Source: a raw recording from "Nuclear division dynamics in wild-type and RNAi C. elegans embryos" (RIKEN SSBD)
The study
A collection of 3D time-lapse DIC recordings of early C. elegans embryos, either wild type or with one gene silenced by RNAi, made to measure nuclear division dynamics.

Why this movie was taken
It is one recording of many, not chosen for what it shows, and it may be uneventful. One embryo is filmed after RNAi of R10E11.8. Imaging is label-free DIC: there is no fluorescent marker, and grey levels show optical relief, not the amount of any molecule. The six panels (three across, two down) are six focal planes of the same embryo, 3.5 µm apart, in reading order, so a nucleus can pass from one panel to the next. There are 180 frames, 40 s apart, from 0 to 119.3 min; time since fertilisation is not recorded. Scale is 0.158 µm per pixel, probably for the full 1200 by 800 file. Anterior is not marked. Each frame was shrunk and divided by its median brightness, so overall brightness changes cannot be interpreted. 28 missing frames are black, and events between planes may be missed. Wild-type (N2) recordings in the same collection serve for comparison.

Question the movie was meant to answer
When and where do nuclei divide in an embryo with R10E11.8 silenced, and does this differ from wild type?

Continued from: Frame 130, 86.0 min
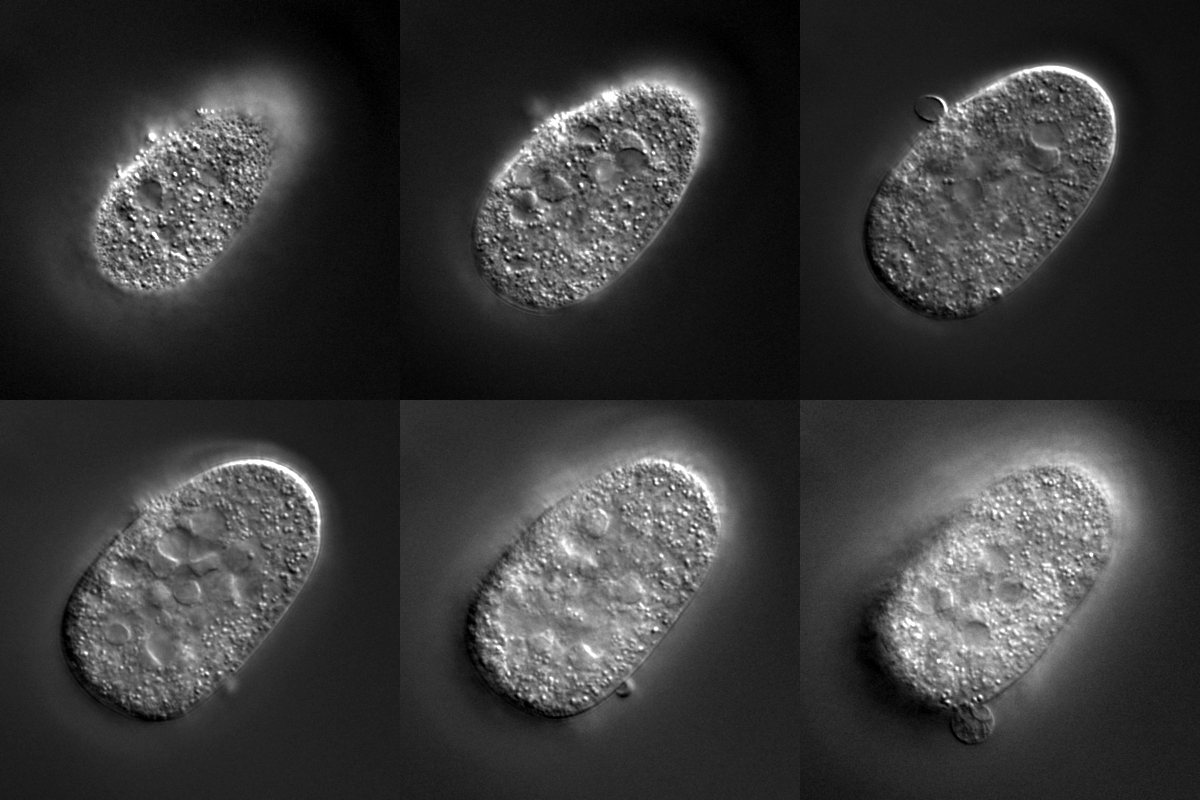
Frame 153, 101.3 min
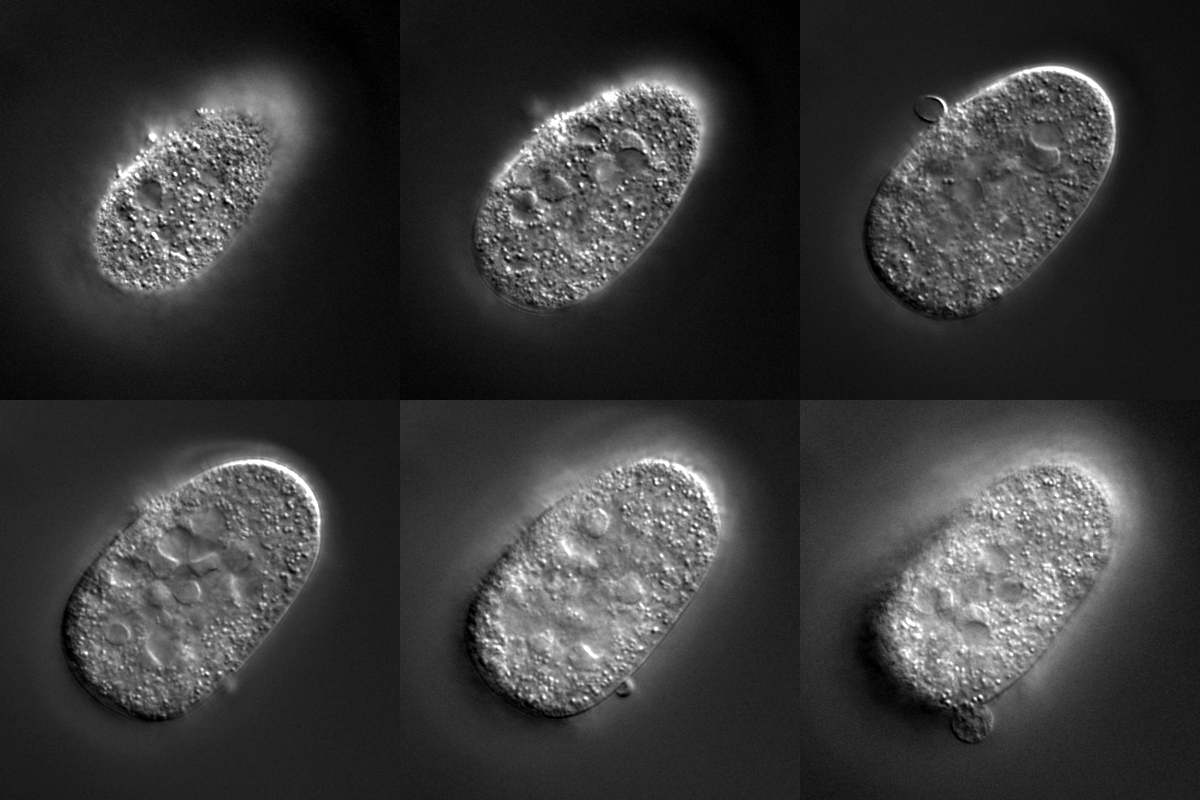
The embryo stays arrested and shows no recovery. Its discs, the partitions of the central cluster and many individual granules keep their places in every plane, and no spindle clearing, daughter pair or furrow appears. A brief checkpoint delay is an unlikely cause, because it would hold nuclei in one phase while motors kept moving the granules.

The embryo also does not visibly swell, shrink or leak: its profile in the middle planes stays constant to about 1%. Its contents are probably close to osmotic balance with the medium, or held by a set cytoplasm. Loss of ion pumping often makes animal cells swell, but the eggshell could resist that here, so a steady outline does not prove that the pumps work.

Even the outer bleb now changes little. Its lumpy contents roughen only slightly and hold their pattern between frames, so the clumping has nearly run its course. Death and deep energy loss remain unseparated, though the lack of any restart makes death somewhat likelier.

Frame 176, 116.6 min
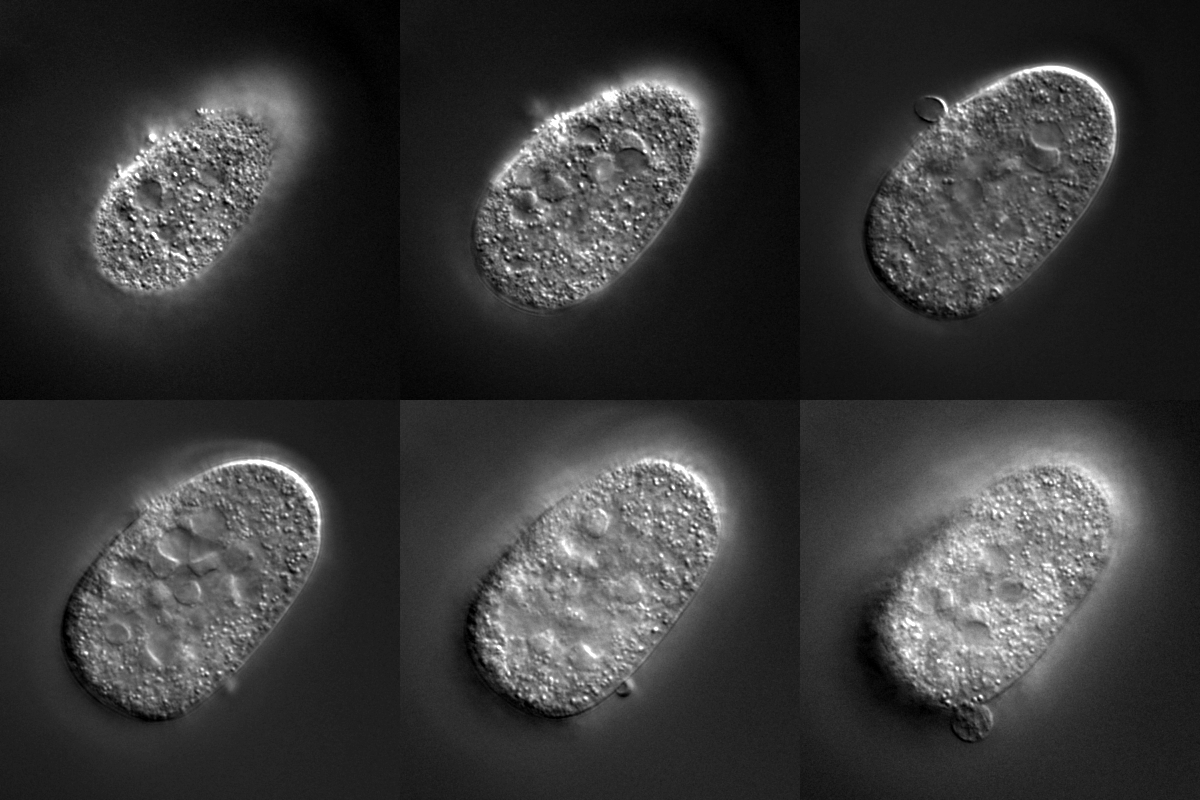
The embryo remains arrested to almost the end of the recording. The discs, the partitions in the central cluster and the granule pattern still match in every plane, and no nucleus divides or breaks down. A few outlines in the last focal plane soften very slightly at most, which a small settling or focus shift explains better than envelope breakdown, because nothing replaces them. No division has been seen for almost two hours, several early wild-type cell cycles.

The embryo also shows no coarse internal decay. Dying cells often digest themselves with lysosomal enzymes that work best in acid, so poor acidification after VHA-1 loss could slow this, though that is a guess and a set cytoplasm would also preserve structure.

The missing furrows say nothing about whether cytokinesis can work here, since no mitosis occurred that should have triggered one. The apparently shared cytoplasm must predate the recording, and its cause, like that of the arrest, remains unknown.

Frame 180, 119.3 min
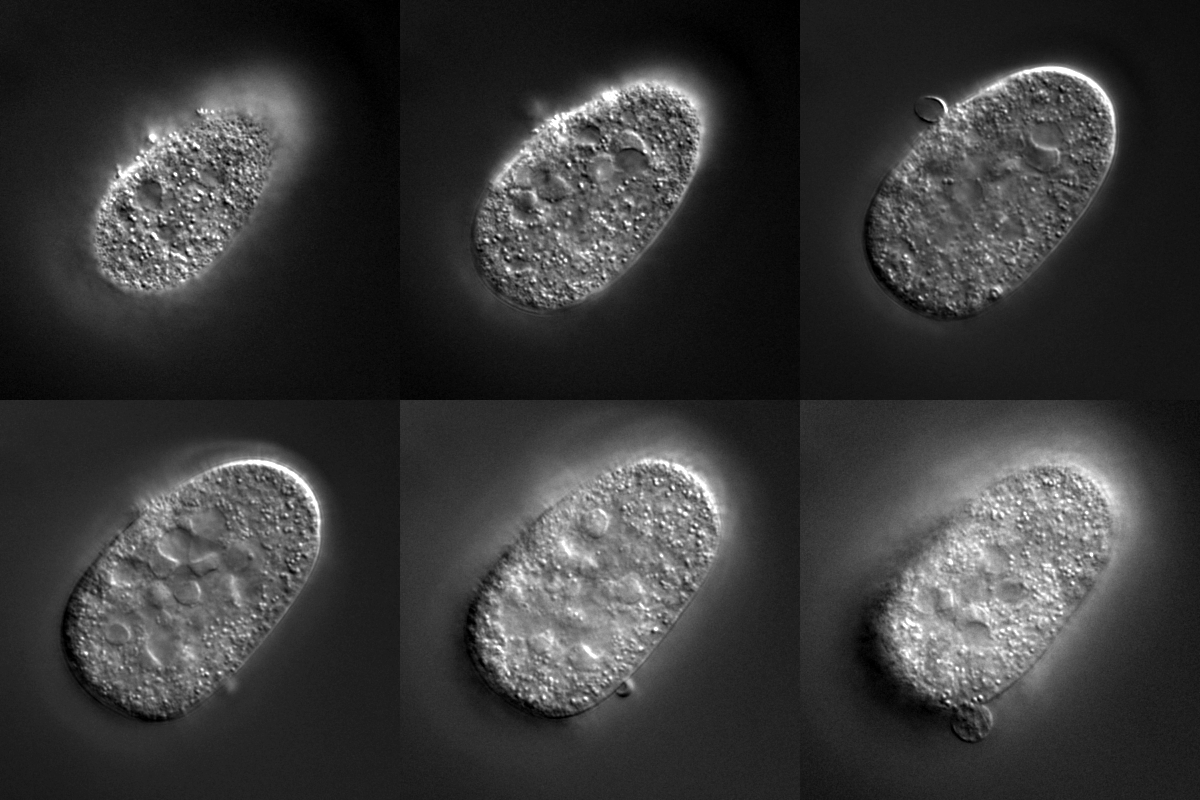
The embryo ends the recording still arrested. Over these last three minutes, its discs, the partitions in the central cluster and its individual granules keep their places in every plane, and even the outer blebs hold their outlines. Its cytoplasm therefore shows no sign of regaining the motor activity or fluidity that a restart would need.

The identity of the discs stays open, because in two hours none did what only a nucleus does, such as breaking down and returning as two daughters. Those whose contents condensed early are the better candidates for nuclei, and those that stayed watery and swelled are more probably vacuoles, which disturbed membrane traffic after VHA-1 loss might produce. Both assignments are guesses.

The embryo thus gives no division time or position to compare with wild type. It shows a lasting standstill, and whether silencing vha-1, mounting damage or energy loss caused it can be judged only from sibling embryos and controls.

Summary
A C. elegans embryo normally multiplies by coupling each nuclear division to a furrow. Centrosomes build a spindle, the nuclear envelope breaks down, chromosomes separate, and cortical actomyosin then divides the cytoplasm. This embryo began with many smooth compartments in granular cytoplasm and no convincing cell boundaries, so whatever produced that layout came before the recording.

The embryo was failing from the first frames: its granules moved far less than in wild type and slowed steadily. From 0 to about 25 min its compartments remodelled into two kinds. Several discs lost their watery look, condensed and shrank, while other compartments swelled with fluid and pressed against them. No spindle, separated chromosomes or daughter pair appeared. From 25 to 55 min these changes slowed to a near stop, and one outer bleb lost about half its diameter, mostly between 28 and 37 min. After that the compartments and granules kept their places to 119.3 min, while another bleb turned mottled from about 65 min and then set. The embryo was arrested and probably dying or dead, although deep energy loss remains possible.

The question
The movie answers only partly. No nuclear division occurred at any time or place that could be seen over 119.3 min, whereas wild-type embryos in the collection divide repeatedly in that time. The frames at 55.3, 101.3 and 119.3 min show this best, because the same compartments persist in corresponding planes. Those at 0 and 24.7 min show real rearrangement but not division. Black frames leave gaps of no more than about three minutes, too short to hide a whole division cycle, but a change between planes could be missed, and some discs may not be nuclei. The movie gives no division timing to compare with N2, and one embryo cannot link the arrest to vha-1 silencing rather than to mounting damage.

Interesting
1. Between about 8 and 25 min several discs reverse their optical relief, becoming denser than the cytoplasm, and shrink from about 5 or 6 µm to 4 or 5 µm, while neighbouring watery compartments enlarge. The first could be nuclei condensing and the second swollen vacuoles. I am fairly sure of the two behaviours but not of the identities. Histone, nuclear-envelope and plasma-membrane markers would tell them apart.

2. Granule movement is weak at the start and dwindles smoothly until the pattern is nearly fixed by about 40 min. This may mark energy loss followed by stiffening of the cytoplasm. I am fairly sure of the slowing but not of its cause. Granule tracking with an ATP sensor, then a recovery test in fresh, oxygenated medium, could separate reversible arrest from death.

3. The outer blebs change differently: one shrinks and sharpens, so it loses water, while another has mobile inner membranes early and turns mottled, then lumpy, between about 65 and 86 min. A weak permeability barrier could let membrane-bound material escape and later clump, as eggshell defects after loss of the V-ATPase-associated VHA-19 might suggest (PMC3388054). This is a guess, and polar bodies or debris are alternatives. Dye exclusion and membrane and DNA markers in sibling and control embryos would test it.

